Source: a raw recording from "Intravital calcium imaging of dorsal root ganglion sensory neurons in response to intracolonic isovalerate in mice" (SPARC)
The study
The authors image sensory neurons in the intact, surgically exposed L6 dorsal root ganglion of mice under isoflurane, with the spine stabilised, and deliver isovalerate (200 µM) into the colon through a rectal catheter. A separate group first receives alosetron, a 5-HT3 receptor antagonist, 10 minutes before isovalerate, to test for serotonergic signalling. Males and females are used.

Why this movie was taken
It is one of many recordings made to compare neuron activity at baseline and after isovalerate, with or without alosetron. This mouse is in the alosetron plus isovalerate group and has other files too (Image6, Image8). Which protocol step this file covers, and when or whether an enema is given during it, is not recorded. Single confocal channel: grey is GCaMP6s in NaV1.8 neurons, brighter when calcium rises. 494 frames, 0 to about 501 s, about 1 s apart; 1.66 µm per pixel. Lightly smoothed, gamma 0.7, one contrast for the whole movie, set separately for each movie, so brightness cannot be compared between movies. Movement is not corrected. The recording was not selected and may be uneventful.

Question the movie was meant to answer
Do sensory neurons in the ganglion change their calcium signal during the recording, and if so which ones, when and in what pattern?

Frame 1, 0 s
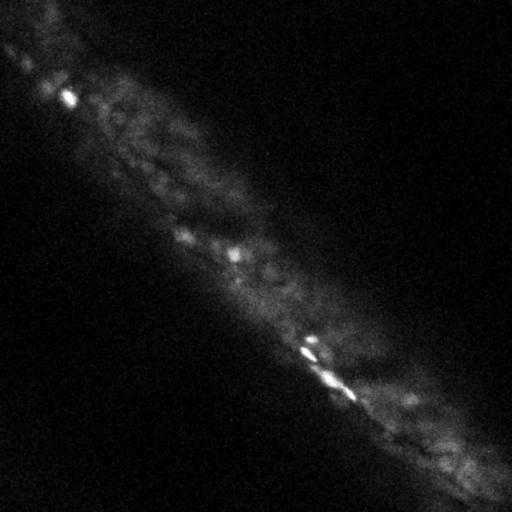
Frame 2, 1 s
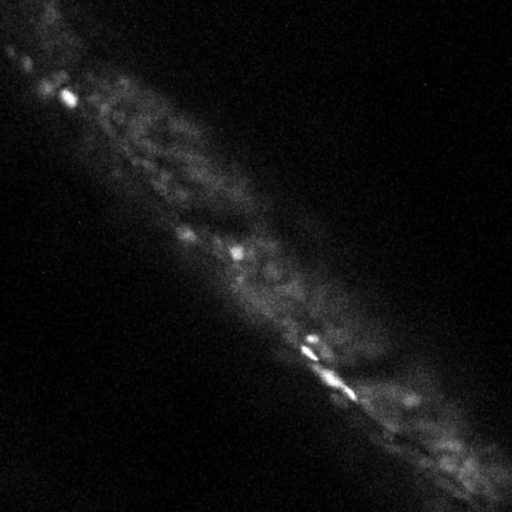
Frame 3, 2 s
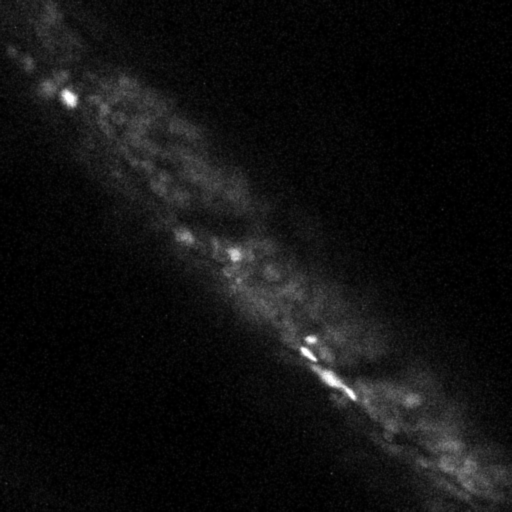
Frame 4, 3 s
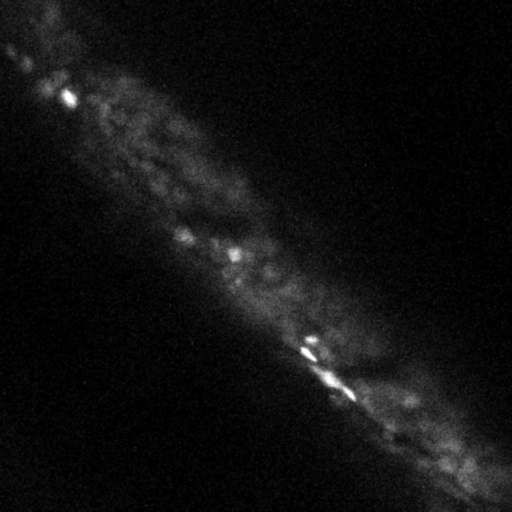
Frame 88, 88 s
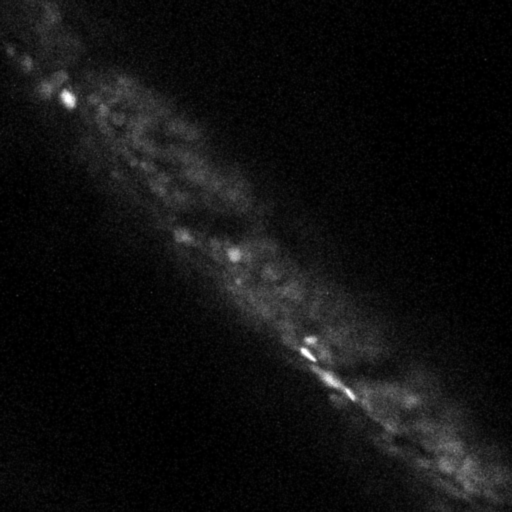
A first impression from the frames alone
One neuron fires about once a minute for the whole recording. Notes: peaks at 48, 102, 167, 229, 297, 363, 429 and 489 s, so intervals of 54-68 s. The faint patch outside the chain is discernible in the 429 s close-up. The notes report a cell in the same place repeating about every 50 frames in Image6. Known: most DRG somata are silent at rest and receive almost no synaptic input, so regular minute-scale bursting with no recorded stimulus is unusual. Inference: it may be an afferent following a slow organ rhythm (colonic contractions, bladder, vasomotion) or a cell with its own slow oscillator. That it persists in an alosetron-group animal does not show 5-HT3 independence, because drug timing is unknown.

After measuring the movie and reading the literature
One sensory neuron bursts about once a minute
In an anaesthetised mouse, one cell in the ganglion that carries sensation from the pelvis and hind body lit up every 53-68 seconds for over eight minutes, far more regularly than random firing would, and none of the nine other cells that could be tested kept its beat; the cause is unknown.

The cause cannot be tested with these files: there is no nerve block, organ pressure or temperature record. What can be tested is whether the rhythm is real, and it is.

Sensory neurons are usually pictured as quiet until their target is stimulated. One cell in this L6 ganglion, outside the bright marginal chain and slightly out of focus, gives eight full bursts plus the tail of one at the first frame, each 9-12 times noise, visible by eye. Intervals are 53-68 s, mean 63 s, CV 0.08; random firing gives so small a spread with probability 5e-6, or 3.5e-4 with a 30 s refractory period. Nothing above a tenth of a burst occurs between. All eight detector settings find the same peaks, and so do frames with no registration or background subtraction. Tissue displacement has almost no one-minute power and is below 0.1 pixel at onsets.

Repetition is partial. In Image6 the same pixel bursts every 43-56 s, but weakly, and a strict detector misses some. In Image8 the matching spot has long plateaus and no one-minute beat. Across six movies from four mice, 5 of 31 repeatedly active ROIs have CV at or below 0.15, all surviving correction for 300 ROIs: this cell, one in Image8 of this mouse, two in one female, and one in a second female. The last, the only other one near a minute, loses its regularity if one small event is counted. So the robust one-minute rhythm belongs to one mouse; regular bursting at 23-36 frames is robust in one other animal. None of nine testable neighbours locks to this cell, though few events each make that a weak test.

What drives it is inference. L6 is rich in colorectal afferents, bladder contractions evoke afferent bursts, and muscular gut afferents respond to contraction, so a slow local contraction in a pelvic organ is my leading explanation at about 45%. Its main difficulty is privacy: a whole-organ rhythm should recruit several cells. An intrinsic or ectopic burst generator (35%) explains that better, but I found no precedent. A thermostat-like stimulus cannot be excluded. Vessel-driven firing was reported only in injured ganglia, in clusters.

The first reader was right on the observation; the unusualness is partly supported. The record mentions baseline activity but not rhythm; the parent paper was not opened. The nearest opened study images spontaneous activity in L4 ganglia. What is left as new is a measured, private, regular burst rhythm in a single L6 soma in vivo. Deciding tests: lidocaine on the nerve, with colonic and bladder pressure and body temperature recorded together.

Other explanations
1) Intrinsic or ectopic slow burst generator in soma or axon (about 35%). For: private beat, different period per cell, near-silence between bursts. Against: untested; interval serial correlation uninformative (-0.07, p 0.60); no published minute-scale DRG pacemaker found.
2) Equipment or surgery cycle, e.g. heating-pad thermostat or drip acting on a thermo- or mechanoreceptor (about 12%; inference, no heating detail in the record). For: regular, period differs between recordings. Against: 0 of 9 testable cells follow it; two periods coexist in one female ganglion.
3) Vasomotion near the cell (about 3%). For: DRG vessel motion can fire neurons after nerve injury. Against: that firing is clustered and was not seen in uninjured DRG; no significant displacement here.
4) Optical artefact or chance (about 2%). Against: no 60 s power in displacement, one-spot localisation, fast rise and slow decay, same peaks in unregistered frames, passes correction for 300 ROIs.
5) Non-neuronal cell, or two overlapping cells (about 3%): unlikely given NaV1.8-driven expression and one compact footprint; not excluded.

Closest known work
NEAREST OPENED: PMC11017743 (passages read): in vivo GCaMP6s imaging of spontaneous activity in mouse L4 DRG with inflamed joint or paw, silenced by lidocaine on the nerve. Same: spontaneous transients in single DRG somata under isoflurane (with urethane). Differs: L4, inflammation; the passages describe no minute-scale regular rhythm. Left as new: the measured regularity and private beat in L6.
PMC9602904 (passages read), nearest mechanism: transient bladder contractions evoke large afferent bursts; whole-nerve recording ex vivo, not one soma in vivo. It cites PMC4810069, which could not be opened.
PMC12140901 (passages read): vessel motion triggers clustered firing in injured DRG, absent in uninjured DRG.
PMC6513768 (passages read): GCaMP6f of colorectal afferents in L6 ex vivo, with stimuli; nifedipine was present, which suppresses smooth-muscle contraction (established knowledge).
PMC6288476 (passages read): review; muscular colorectal afferents respond to contraction.
PMC5106201 (passages read): GCaMP3 in vivo; no spontaneous activity after saline, which contrasts with this dataset.
PMC11948904 (opened, no match for rhythm words).
PMC12206439, PMC9539274 (openings only, not opened): spontaneous primary-afferent and dorsal horn activity.

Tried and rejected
AGAINST THE READING: Image8 shows no one-minute rhythm at the matching spot; Image6 needs a lower threshold to give 5 bursts; no CV <= 0.15 cell in Image6 or 11-2e Image3; the 54-frame cell in female 6-2-141 loses regularity if one small event is counted. Trace correlates 0.56 with its surrounding ring, which contains the cell's own blur. A weak zero-lag patch lies about 410 µm away; that cell has only two or three large events, two of them near bursts.
REJECTED: motion or aliasing; processing artefact; shared ganglion rhythm, since 0 of 9 other cells with 3 or more classifiable events lock to the burst phase (Rayleigh p >= 0.30), though with few events each only strong locking would be detected; regularity as a general property, since median CV of the 6 Image7 ROIs with at least 6 events is 0.40.
NOT CLAIMED: clock versus renewal (one of five cells, lag-1 -0.59, p 0.016 uncorrected); progressive slowing (too few intervals); any isovalerate, alosetron or sex effect (timing unknown, too few animals).

